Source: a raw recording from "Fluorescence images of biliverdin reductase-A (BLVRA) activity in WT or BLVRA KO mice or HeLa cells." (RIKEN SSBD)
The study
The collection compares SV40 large T-immortalised mouse embryonic fibroblasts from wild-type and Blvra-/- mice, imaged before and after 1 µM ionomycin (a Ca2+ ionophore) in two independent experiments. Biliverdin reductase-A converts biliverdin, the chromophore NIR-GECO1 needs, to bilirubin.

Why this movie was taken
It is one of the wild-type controls; "N2" and "WT2" probably mean second experiment, second wild-type recording. Cells express NIR-GECO1-P2A-EGFP. Left, grey: NIR-GECO1 (635 nm excitation), an inverse calcium indicator, dimmer when Ca2+ rises; weak signal may include autofluorescence. Right, green: the same field, free EGFP (488 nm), an expression reference, not a calcium sensor. One confocal plane, 20x, 1.242 µm/pixel, each panel about 633 x 631 µm. 40 unevenly spaced frames, 0 to 1021 s, about 20-30 s apart. Ionomycin treatment is inferred; addition is placed between frames 3 and 4 (43-64 s), where the raw field jumped 5 µm and focus probably shifted, which would affect both panels. The jump was removed by translation and cropping. Light smoothing; fixed contrast per channel, gamma 0.7, so brightness cannot be compared between panels or movies. No bleach correction; the brightest EGFP saturates.

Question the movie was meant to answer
Does NIR-GECO1 fluorescence in wild-type fibroblasts change after ionomycin, when and in which cells, and does EGFP or cell shape change too?

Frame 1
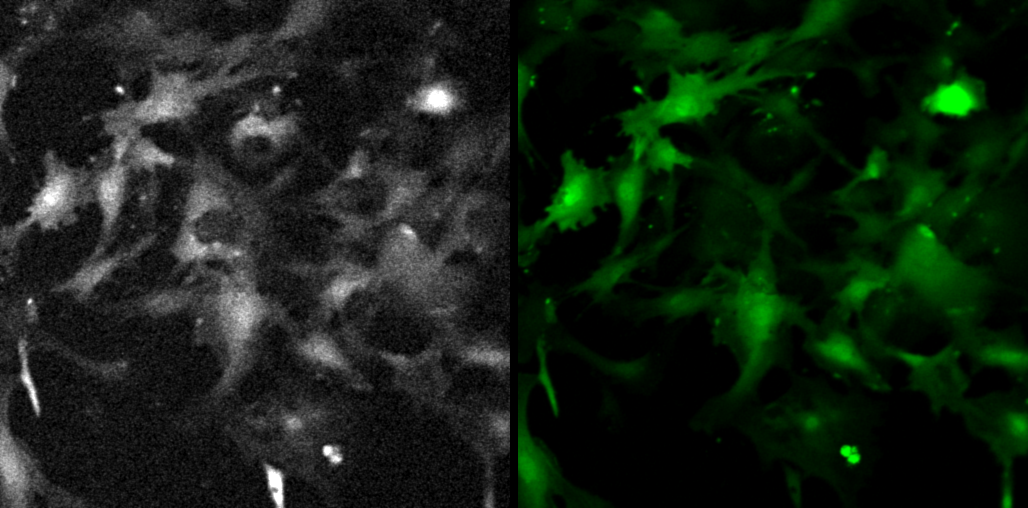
These wild-type fibroblasts carry a calcium reporter that depends on their own haem metabolism. Haem oxygenase makes biliverdin, which NIR-GECO1 must bind to fluoresce, while BLVRA competes for the same pigment by reducing it to bilirubin, so in wild-type cells chromophore supply probably limits the signal. P2A yields EGFP as a separate protein from the same transcript, so it reports expression and cell shape. Pumps normally hold cytosolic Ca2+ near 100 nM against millimolar levels outside; ionomycin should carry Ca2+ across the plasma membrane and out of stores, dimming NIR-GECO1.

Before the presumed addition, most cells look adherent and spread, with tapered processes and spiky margins. Many are visible in NIR-GECO1, consistent with some chromophore-loaded sensor at low Ca2+, though one frame cannot establish resting Ca2+. EGFP varies widely between cells, as expected from uneven expression, and fills cell bodies and processes.

The two signals do not always match: a large central cell and a ring-like one above it show perinuclear NIR signal around a dark, probably nuclear, area, yet little EGFP. Autofluorescence may contribute there, so strongly EGFP-positive spread cells are the safer reporters. A compact bright cell and a cluster of small round bodies may be rounded or dying already.

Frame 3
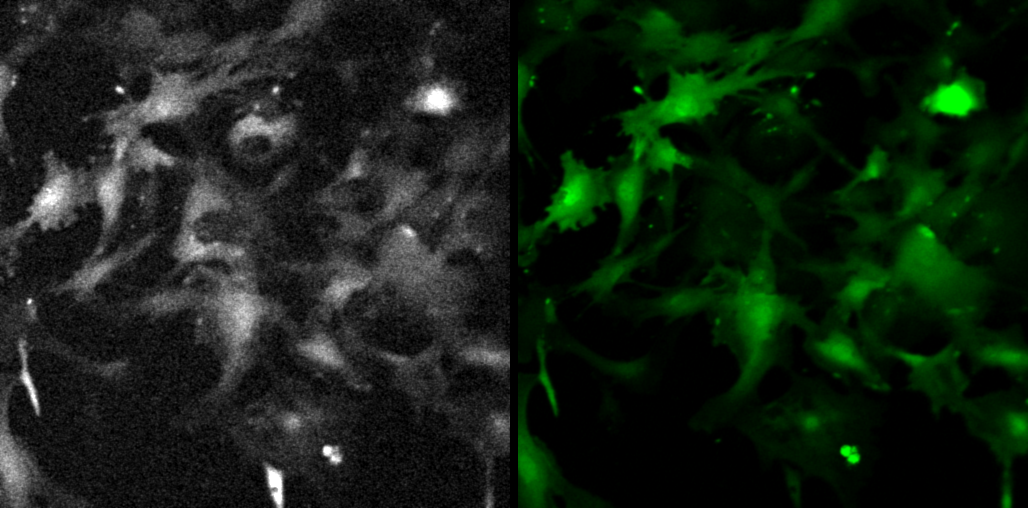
The fibroblasts are still in their resting state. Cells with clear EGFP keep the same NIR-GECO1 signal, within about 1% on average across the three frames, so no shared calcium transient is visible. A sustained Ca2+ rise should dim the sensor across responsive cells while sparing EGFP, and neither the strongly expressing spread cells nor their neighbours do this. This is the third frame, so it is probably the last one before ionomycin and serves as the baseline.

The steadiness over these three frames suggests that Ca2+ and chromophore-bound sensor are near steady state, and that bleaching is minor so far: neither NIR-GECO1 nor EGFP declines. Brief or small Ca2+ signals could still fall between frames or below the noise.

EGFP distribution, spiky margins and tapered processes are also essentially unchanged, so adhesion and cortical tension look balanced before any treatment.

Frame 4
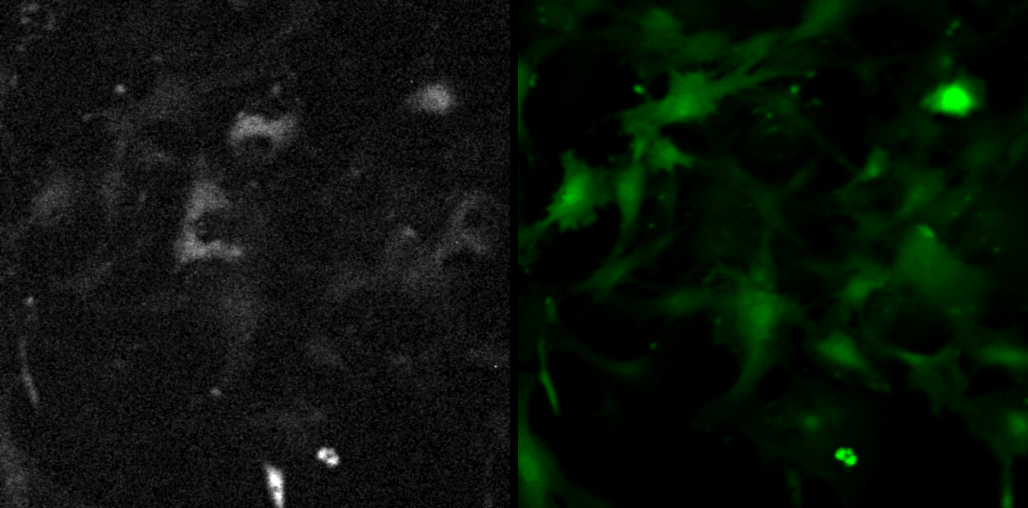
Cytosolic Ca²⁺ has probably surged throughout the population: NIR-GECO1 falls to roughly a tenth of baseline in the spread, EGFP-positive fibroblasts within one frame interval. EGFP also drops, to a little over half, and by nearly the same fraction in thick, thin, bright and faint unsaturated cells, which points to a shared optical change such as the focus shift. Even after allowing for that, only about a quarter of the sensor signal remains, so focus alone cannot explain the loss. In a sister wild-type recording without an EGFP drop, NIR-GECO1 still fell to about 30%. Ionomycin probably lets Ca²⁺ in from the medium and out of stores; Ca²⁺-bound calmodulin, inserted beside the sensor's biliverdin site (PMC7723245), then weakens its emission. The drop is too abrupt for pigment turnover or gradual bleaching, though a pH change could add to it.

The two EGFP-poor cells keep about half their perinuclear NIR signal, the same fraction as their EGFP, so they show little or no Ca²⁺-specific loss. A similar perinuclear patch becomes visible among the dimmed cells at the right. This favours autofluorescence, perhaps lysosomal, or sensor that no longer responds. The small round bodies and a bright sliver at the lower edge also persist, while the compact bright cell keeps about a quarter of its NIR signal.

Spread cells keep their processes and spiky margins, so the Ca²⁺ response precedes any clear shape change.

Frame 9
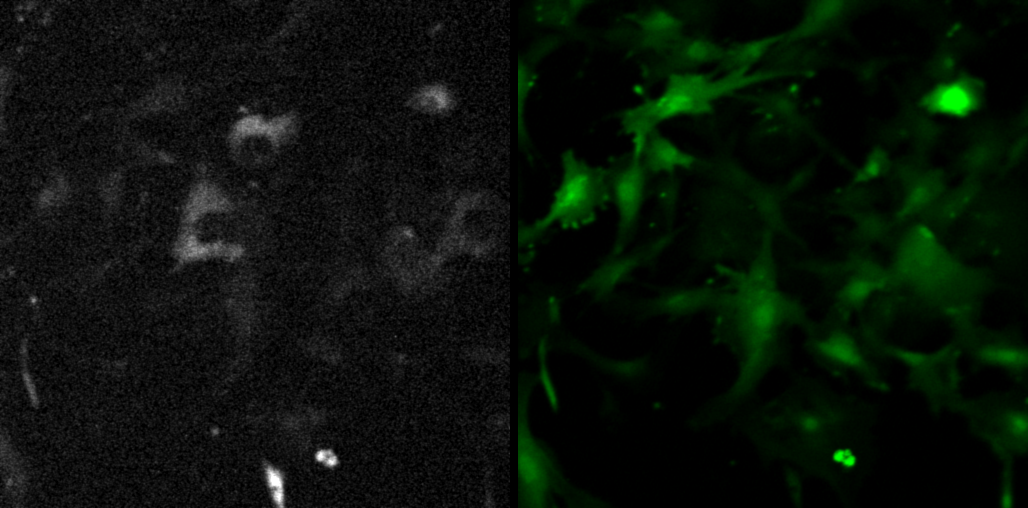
Cytosolic Ca²⁺ probably stays high: NIR-GECO1 remains near background in the spread, EGFP-positive fibroblasts for these two minutes and sinks slightly further, with no rebound. Ionomycin presumably keeps carrying Ca²⁺ in faster than pumps remove it, although a saturated sensor would hide partial recovery, and quenching cannot be separated here from slow bleaching.

A slower structural response now seems to begin. From about 157 s, the strongly expressing cell at the left margin shows its lower spikes as separate, blunt knobs, and by 209 s the bright cell above it and the EGFP-positive central cell with the long lower process also have sharper, more finger-like edges. EGFP rises by about a tenth across the field up to 157 s, which fits focus settling, but the bodies of the two bright left-hand cells brighten further by 209 s, as expected if they are thickening. Ca²⁺-calmodulin could be activating myosin light-chain kinase, so actomyosin thickens the body and pulls the edge back between adhesions; early blebbing is another possibility. Focus settling probably contributes to the sharper edges, since the EGFP-poor ring-like cell also gains a clearer perinuclear outline.

That cell and its EGFP-poor neighbour keep their NIR signal at the level reached after the drop, further supporting a Ca²⁺-insensitive source.

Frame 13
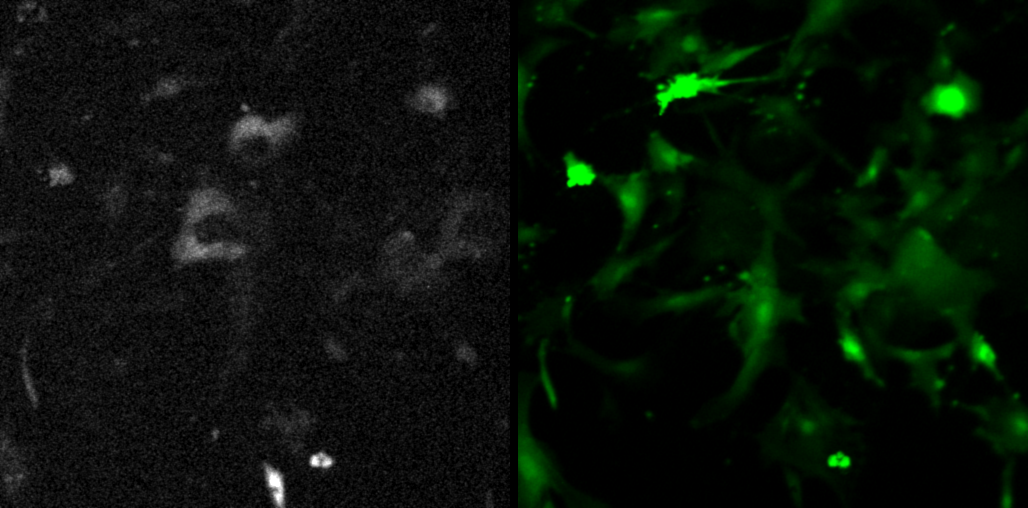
Contraction now overtakes adhesion in several fibroblasts. The left-margin cell draws in gradually until 262 s, then loses its long lower process and collapses into a compact, knobby body by 288-314 s. The strongly expressing cell above it narrows steadily, then abruptly loses its lower attachment between 288 and 314 s. Two cells at the lower right also compact from about 262 s. This slow build-up and sudden release fits actomyosin tension pulling out weakening adhesions; sustained Ca²⁺ could drive it through myosin light-chain kinase and calpain, which cuts the adhesion protein talin (PMC3319578).

EGFP becomes intense in exactly these cells, probably because the same cytosol is packed into a smaller, thicker body. Its retention argues against gross membrane rupture. Small NIR-GECO1 patches sharpen there too, so they probably reflect concentrated residual signal, not Ca²⁺ recovery.

Many neighbours are still attached with NIR-GECO1 low, but their margins are drawing in too: the EGFP-covered area has shrunk by about a tenth since 209 s, and the triangular cell below the large right-hand fibroblast loses part of its lamella between 262 and 314 s. Shape responses thus differ in strength and timing far more than the early dimming. The localised collapse makes focus settling a poor main explanation.

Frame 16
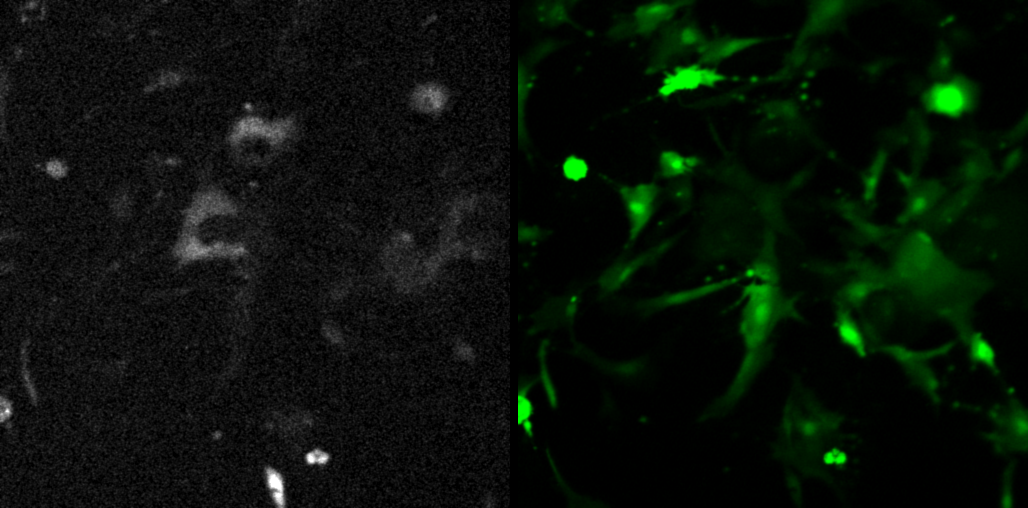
The retraction becomes widespread, while the cell that collapsed earlier finishes rounding. At the lower-left edge, a broad cell still spread at 314 s has snapped into bright streaks by 340 s and is a compact body by 367 s, leaving a thin tail with beads. Losing its hold within about 50 s again suggests contraction beating adhesion. Less dramatic retraction runs through the rest of the field: by 393 s the EGFP-covered area is about a fifth smaller than at 209 s, gaps have opened among the cells at the right, and the broad cell beside the small round bodies has pulled in its margins and left rows of small beads. The left-margin cell loses its knobs and becomes a smooth ball by 367-393 s, probably as its remaining anchors release and cortical tension evens out. It stays very bright with EGFP, so gross lysis is unlikely.

The strongly expressing upper cell becomes more compact, trailing beaded threads. These are probably retraction fibres pearling under membrane tension as their cytoskeleton weakens. The EGFP-positive central cell draws in more modestly, with sharper fingers along its edge, and remains continuous with its long lower process.

NIR-GECO1 stays low in spread cells. A clear new patch appears where the lower-left cell compacts, supporting concentration of residual signal over Ca²⁺ recovery. Release times thus differ by minutes, perhaps reflecting differences in adhesion or contractility.

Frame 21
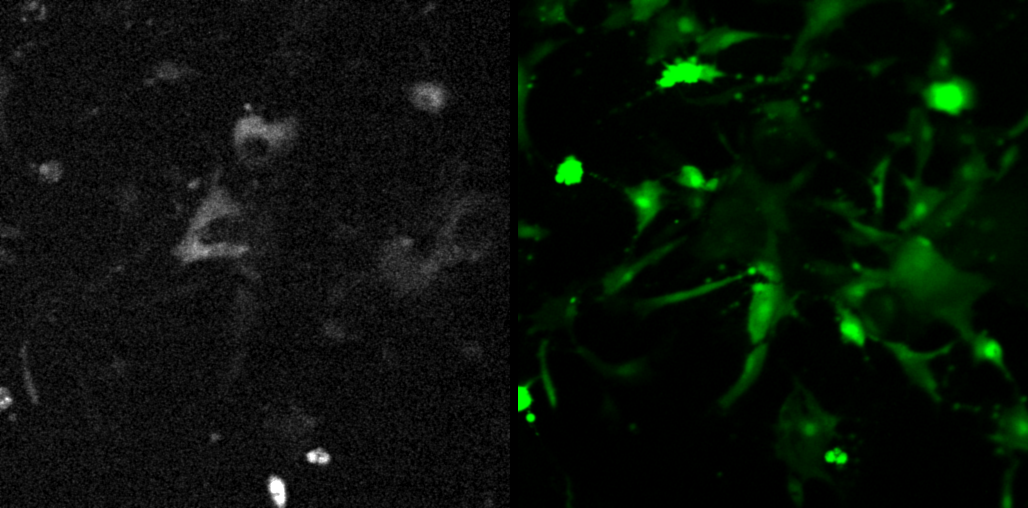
Rounding gives way to blebbing in the cell that had become a smooth ball near the left margin. Its outline is slightly angular by 419 s, lobed by 445 s and a cluster of rounded knobs from 471 s, and its projected area grows by nearly a third between 393 and 524 s. Myosin-driven pressure is probably pushing membrane off a cortex weakened by sustained Ca²⁺; early death could look the same. Its rounding was therefore a stage, not an endpoint. EGFP is largely retained, but saturation would hide a partial leak.

The upper strongly expressing cell also swaps thin spikes for blunter lobes. The compact lower-left cell now has a separate EGFP-filled bead beside it, either a bleb or a remnant of its tail.

The EGFP-positive central cell keeps contracting, and its body begins to part from the long process below. A notch is present by 497 s and a narrow dark gap, perhaps crossed by faint strands, by 524 s, while both sides stay bright. The process already had a brighter spindle-shaped core within a dimmer sheath, so the body may be retracting off an underlying neighbour instead of severing its own process. The lower-right cells round further.

NIR-GECO1 shows no recovery in spread cells. The EGFP-poor central cell's perinuclear signal slims into a triangle, suggesting that it changes shape too.

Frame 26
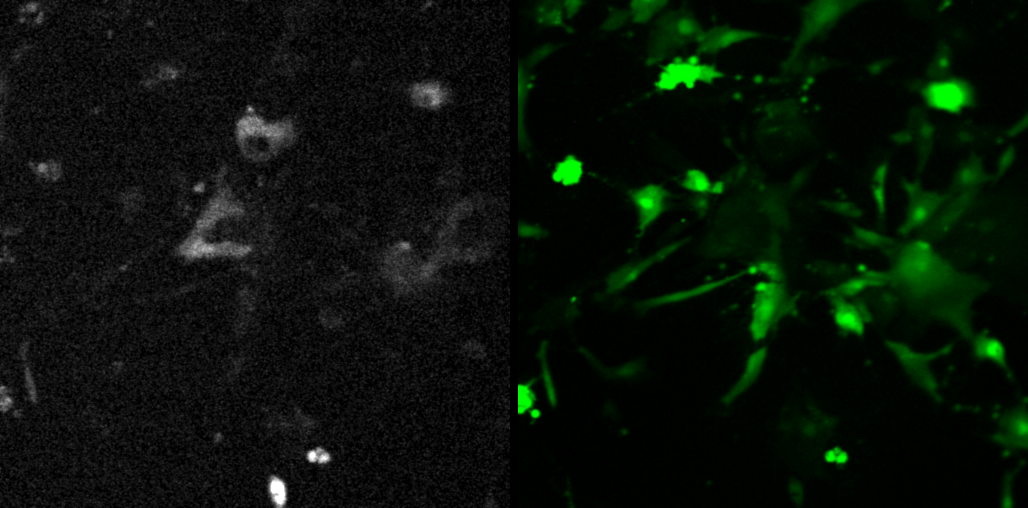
At least one fibroblast now seems to lose cytosolic protein instead of contracting further. The broad cell beside the small round bodies near the lower edge had already drawn in its margins but never rounded; its EGFP begins to fall between 550 and 576 s and is down to about a third by 654 s. Its neighbours, including those round bodies, stay bright, so bleaching or a general focus shift is unlikely. Free EGFP is small enough to escape through a ruptured membrane, so Ca²⁺ overload has probably permeabilised this cell, although local detachment could also dim it. The faint EGFP background between cells rises slowly over the same minutes, consistent with protein escaping into the medium here and outside the field. The cell's faint NIR patch persists, consistent with retained autofluorescence.

Blebbing continues elsewhere. The upper strongly expressing cell develops rounder lobes, while the blebbed cell near the left margin has fewer, broader ones, perhaps as blebs merge. From about 576 s, the compact cell beside the large right-hand fibroblast broadens and becomes frilled, with its EGFP still bright. The gap between the central EGFP-positive body and the process below it widens, yet both parts keep their EGFP.

NIR-GECO1 shows no recovery in spread cells, and some cells remain spread while others are compact, blebbed or fading, so the same ionophore leads to different outcomes.

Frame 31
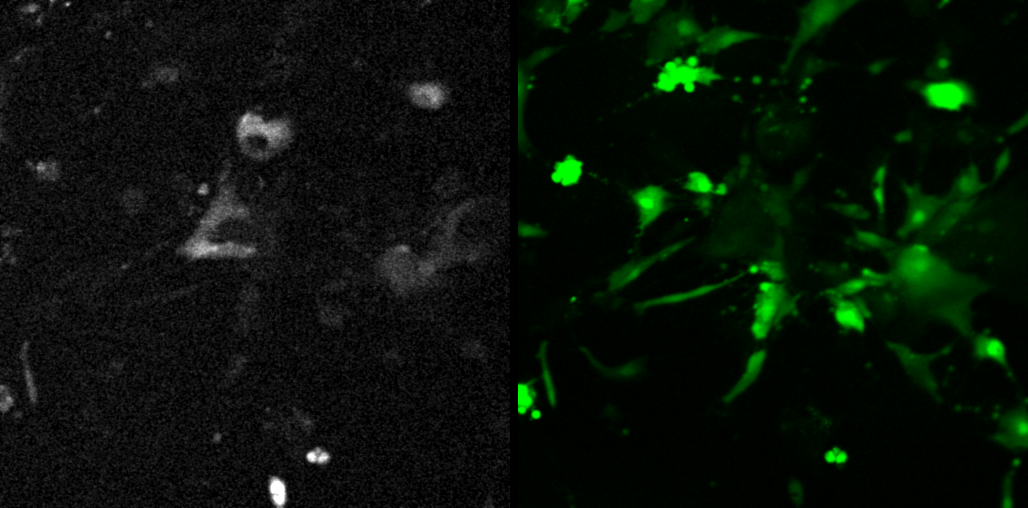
Contracted fibroblasts remodel slowly, while loss of cytosolic protein begins in a second attached cell. The triangular cell below the large right-hand fibroblast, which had earlier pulled in its lamella but never rounded, starts to dim at about 733 s and has lost roughly a quarter of its EGFP by 785 s with little change of outline. Membrane permeabilisation is the likeliest cause, though it could also be lifting from the focal plane. The first fading cell, beside the small round bodies, dwindles to faint specks, consistent with nearly complete loss of cytosolic EGFP.

The upper strongly expressing cell turns its blunt lobes into rounder, grape-like blebs while staying in place. In other cells, blebs usually retract over 1-2 minutes as a new cortex forms and contracts beneath the membrane (PMC4632591), and cortex rebuilding in retracting blebs depends on a fall in local Ca²⁺ (PMC7817837). Blebs that last throughout these two minutes suggest that this repair is failing, perhaps through sustained Ca²⁺ or falling ATP, although individual bleb cycles could be missed at this frame rate. This cell remains saturated with EGFP, so it shows no obvious leak.

At the upper rim of the EGFP-poor central cell, a thin EGFP-filled process shortens and its tip swells into a rounded bulb by 785 s, so it is probably retracting and not an isolated bleb.

Spread cells show no NIR-GECO1 recovery, so restored Ca²⁺ control is not evident.

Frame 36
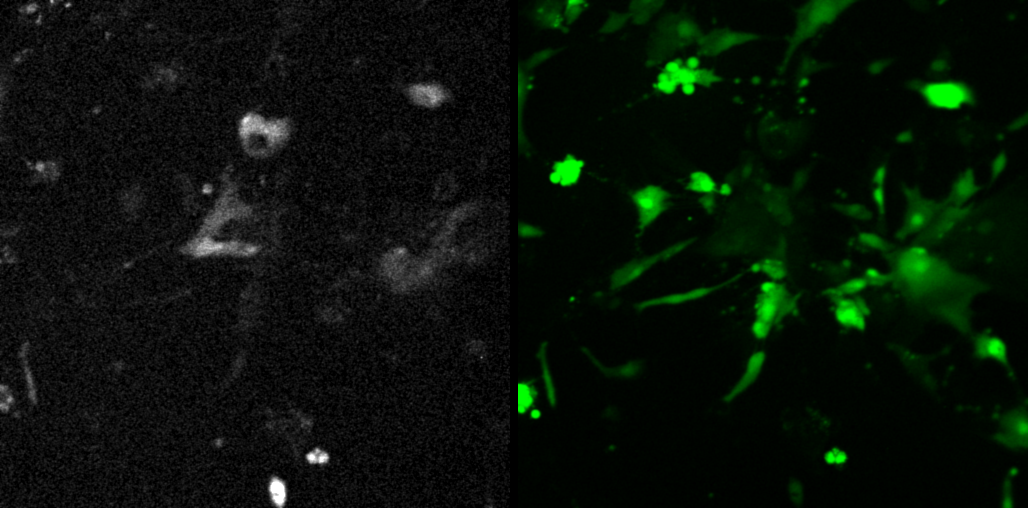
A second attached fibroblast is losing most of its cytosolic protein. The triangular cell below the large right-hand fibroblast, already dimming, falls to a little over half its peak EGFP by 838 s and below a third by 916 s without rounding or blebbing, its shrunken outline almost unchanged. Neighbours such as the large right-hand fibroblast do not dim, so bleaching or a general focus shift is unlikely. Membrane permeabilisation remains the likeliest cause, though local lifting out of the focal plane could contribute. It had drawn in its lamella minutes earlier, then held its EGFP until about 733 s, so a cell that stays attached has not necessarily escaped injury. Ca²⁺ overload may be exhausting ATP or membrane repair at different rates in different cells.

The upper contracted cell's blebs become fewer, larger and rounder, perhaps by merging or swelling. From about 864 s its EGFP starts to come out of saturation, and by 916 s its total signal is down by about a tenth with almost no change in outline. This could be an early leak or dilution by swelling, and saturation may have hidden its start.

The remaining spread cells change little, and NIR-GECO1 shows no recovery in them.

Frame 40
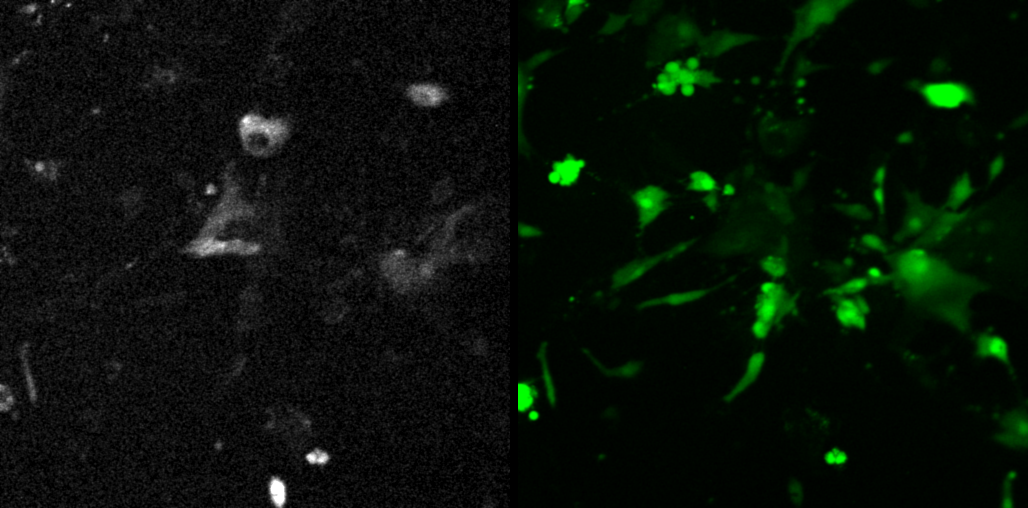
The system ends with injury still progressing about 15 minutes after the probable Ca²⁺ rise. The clearest change is in the upper blebbed cell: its round blebs persist in place, yet its EGFP keeps falling and by 1021 s is about a third below its 785 s level. Gradual membrane leak is probable, although dilution by swelling or a shift out of plane could contribute. Some other compact cells dim by about a fifth, while the ball near the left margin loses less than a tenth and the large right-hand fibroblast does not dim. The triangular cell continues to fade, to under a fifth of its peak.

Retraction also continues. The slender fibroblast left of the contracted central cells at 916 s reaches them with a long process ending in a small EGFP-filled knob. The knob is gone by 942 s, and the process then thins and shortens toward its own cell body through 1021 s, while the body keeps its EGFP. Its distal adhesion has probably let go, leaving cortical tension and a weakening cytoskeleton to draw the process in; thinning below detection could exaggerate the shortening.

NIR-GECO1 ends without recovery in spread cells. The fast, nearly uniform dimming fits a shared Ca²⁺ rise, whereas contraction, blebbing and EGFP loss follow at different times in different cells. Because ionomycin addition is inferred and bleaching uncorrected, the late low signal alone cannot prove that Ca²⁺ stayed high.

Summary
NIR-GECO1 fluoresces only when it binds biliverdin, a pigment that BLVRA removes, and it dims when Ca²⁺ rises. From 0 to 52 s, spread wild-type fibroblasts held a steady signal. By 79 s EGFP-positive cells had dimmed to roughly a tenth of baseline, probably because ionomycin flooded the cytosol with Ca²⁺. No recovery followed.

Structural responses came later and differed between cells. Edges sharpened from about 157 s. Between 262 and 393 s several cells collapsed, concentrating their EGFP, and many others drew in their margins, as expected if actomyosin tension overcame weakening adhesions; the EGFP-covered area shrank by about a fifth from 209 to 393 s. The ball-like cell near the left margin blebbed from 445 s, and blebs persisted on contracted cells to the end, suggesting failed cortical repair. Two attached cells that had partly retracted lost EGFP without rounding, from about 550-576 and 733 s, and the upper blebbed cell began to lose it from about 864 s, probably through permeabilised membranes. A shared, fast Ca²⁺ rise therefore probably led to contraction, blebbing and leakage on separate schedules.

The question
Partly answered. NIR-GECO1 falls in nearly all spread, EGFP-positive fibroblasts between the 52 and 79 s frames (recorded at 43 and 64 s) and stays low to the end. EGFP drops to about 55% at the same step, almost equally in unsaturated cells, as a focus or optical shift would do; corrected for it, about a quarter of the sensor signal remains. In a sister wild-type recording without an EGFP drop, NIR-GECO1 still fell to about 30%, so focus alone does not explain the dimming. Two central EGFP-poor cells keep about half their perinuclear signal, matching their EGFP, so they show little Ca²⁺-specific change; the compact bright cell keeps about a quarter. Later, EGFP brightens in compacting cells (209-393 s), disappears from two attached cells (largely by 681 and 942 s) and declines in the upper blebbed cell by 1021 s. Shape changes clearly, but after the dimming (compare 79, 209, 393 and 785 s). One Blvra-/- recording regained part of its NIR-GECO1 signal, so loss of recovery is not inevitable under this imaging. Inferred addition, missing vehicle control and uncorrected bleaching leave cause and late Ca²⁺ unproven.

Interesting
1. EGFP loss does not follow shape. Two cells fade without rounding, the upper blebbed cell fades late, and the blebbed ball near the left margin largely keeps its EGFP. Membrane failure may be separable from contraction. The slowly rising EGFP background between cells, absent from two sister recordings with little retraction, fits release into the medium. Confidence is moderate, because one plane can miss a lifting cell. Propidium iodide with z-stacks, with and without a myosin inhibitor, would test this.

2. EGFP-poor cells keep perinuclear NIR signal that shows no Ca²⁺-specific drop but follows cell shape; the ring-like cell is compact by 785 s. Lysosomal autofluorescence, such as lipofuscin, is likely, and I am fairly confident it is not a normal Ca²⁺ readout. Untransfected cells, spectral imaging and a lysosome marker would decide.

3. The EGFP-positive central cell's long lower process parts from its body at about 497-550 s, yet keeps EGFP at 1021 s, with faint strands still visible in the gap. It may have pinched off and resealed, but the spindle-shaped core seen within it beforehand makes an underlying neighbour at least as likely, so confidence is low. A membrane dye, nuclear stain and photobleaching of one part would show whether cytosol is still shared.

